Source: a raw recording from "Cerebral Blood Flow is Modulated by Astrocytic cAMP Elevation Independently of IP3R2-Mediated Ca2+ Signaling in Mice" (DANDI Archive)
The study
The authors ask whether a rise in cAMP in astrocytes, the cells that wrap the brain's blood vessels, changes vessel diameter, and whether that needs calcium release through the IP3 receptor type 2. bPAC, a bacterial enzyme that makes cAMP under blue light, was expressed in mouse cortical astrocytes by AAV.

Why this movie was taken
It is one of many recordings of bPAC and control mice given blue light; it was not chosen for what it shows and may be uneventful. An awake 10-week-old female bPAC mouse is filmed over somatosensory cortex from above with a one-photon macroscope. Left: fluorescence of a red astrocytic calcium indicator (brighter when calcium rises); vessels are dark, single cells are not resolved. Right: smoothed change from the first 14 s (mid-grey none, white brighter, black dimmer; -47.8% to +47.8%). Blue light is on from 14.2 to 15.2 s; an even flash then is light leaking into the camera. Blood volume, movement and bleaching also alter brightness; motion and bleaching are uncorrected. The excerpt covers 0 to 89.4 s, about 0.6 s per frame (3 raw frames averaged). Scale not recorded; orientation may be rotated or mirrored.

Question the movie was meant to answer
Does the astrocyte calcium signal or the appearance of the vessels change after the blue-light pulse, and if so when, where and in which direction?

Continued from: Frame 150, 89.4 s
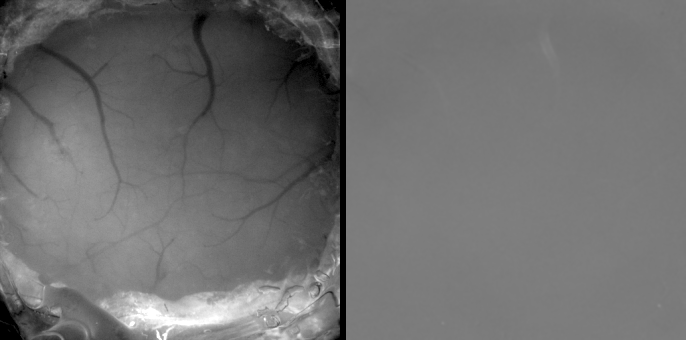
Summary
Astrocytes wrap cortical vessels, and their calcium is thought to influence vessel tone. Here blue light activates bPAC, which makes cAMP inside them; the movie reports calcium, not cAMP.

Before light, the cortex drifted by about 5% either way, probably through blood volume, arousal or small movements. At 14.4 s leaking light lifted it by about 20 points and hid any early response. It was about 36% above baseline at 15.0 s and kept brightening to about 40% at 15.6 s after the light ended, so astrocyte calcium very probably rose almost everywhere together. It peaked at 15.6–16.2 s, lost half its height by about 19 s, and fell to about 11% centrally by 22.2 s and 6% by 29.4 s, probably as pumps cleared calcium. A control mouse given the same pulse was back at baseline by 15.6 s, so photoactivation of the indicator probably contributed little.

Smaller shared rises, to about 12, 11, 10 and 8%, peaked near 26, 36.6, 44.4 and 66.6 s. Each began as the brain shifted slightly, so arousal is a likelier cause than bPAC. The cortex ended near baseline. One probable vein narrowed locally from about 35 s onward.

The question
For calcium the answer is yes. The astrocyte signal increases across the cortex within about a second of light onset, most on the side with the strongest indicator, then decays over some ten seconds with a weaker tail. The key frames are 15.6 s, which shows brightening after the light, and 16.2–22.2 s, which show decay. Two further recordings of this mouse and one of another bPAC mouse show a similar response; the one control checked does not. This supports cAMP as the trigger but does not show how it raises calcium.

For vessels there is change, but none that can be tied to the light. The trunks look dim at 15.0–20 s because the surrounding tissue brightens; their calibre holds within about 3%. The widest stretch of one trunk then narrows by about 8% at 36 s, 15% by 55 s and up to 18% near 68 s, and stays about 15% narrower. A thin oblique vessel darkens repeatedly, usually two to three seconds after movement, including before the light. It stays somewhat darker after the pulse, so a small bPAC contribution cannot be excluded.

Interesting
1. The trunk narrows along one stretch only, from both sides, and stays narrow after the brain has moved back. Draining veins lose blood at locomotion onset in other work [PMC11931294], and local pressure could also squeeze a vein. I am confident of the narrowing, not of its cause. Two further recordings of this mouse lack lasting narrowing there, which argues against bPAC. Two-photon line scans with movement tracking, and many controls, would test this.

2. The oblique vessel absorbs up to 50% more light, relative to the trunks, after movements. It is probably an arteriole dilating with arousal, too thin here for its width to be measured. Confidence is moderate. Labelled plasma, smooth-muscle labelling and comparison of bPAC and control mice at matched movement would show whether cAMP adds to it.

3. The light response is largest on the side with the strongest indicator, while the rise at 66 s is at least as large on the opposite side. Background fluorescence alone would not reverse the pattern, so uneven blue light or bPAC expression is more likely, although blood may shape the later rises. Separately, a rounded patch gains about four-fifths as much as its surroundings in every swing, including before light, so it is diluted or sparsely labelled rather than unresponsive. Confidence is low to moderate. Mapping illumination, bPAC and indicator expression, with a haemoglobin-corrected channel, would separate these.

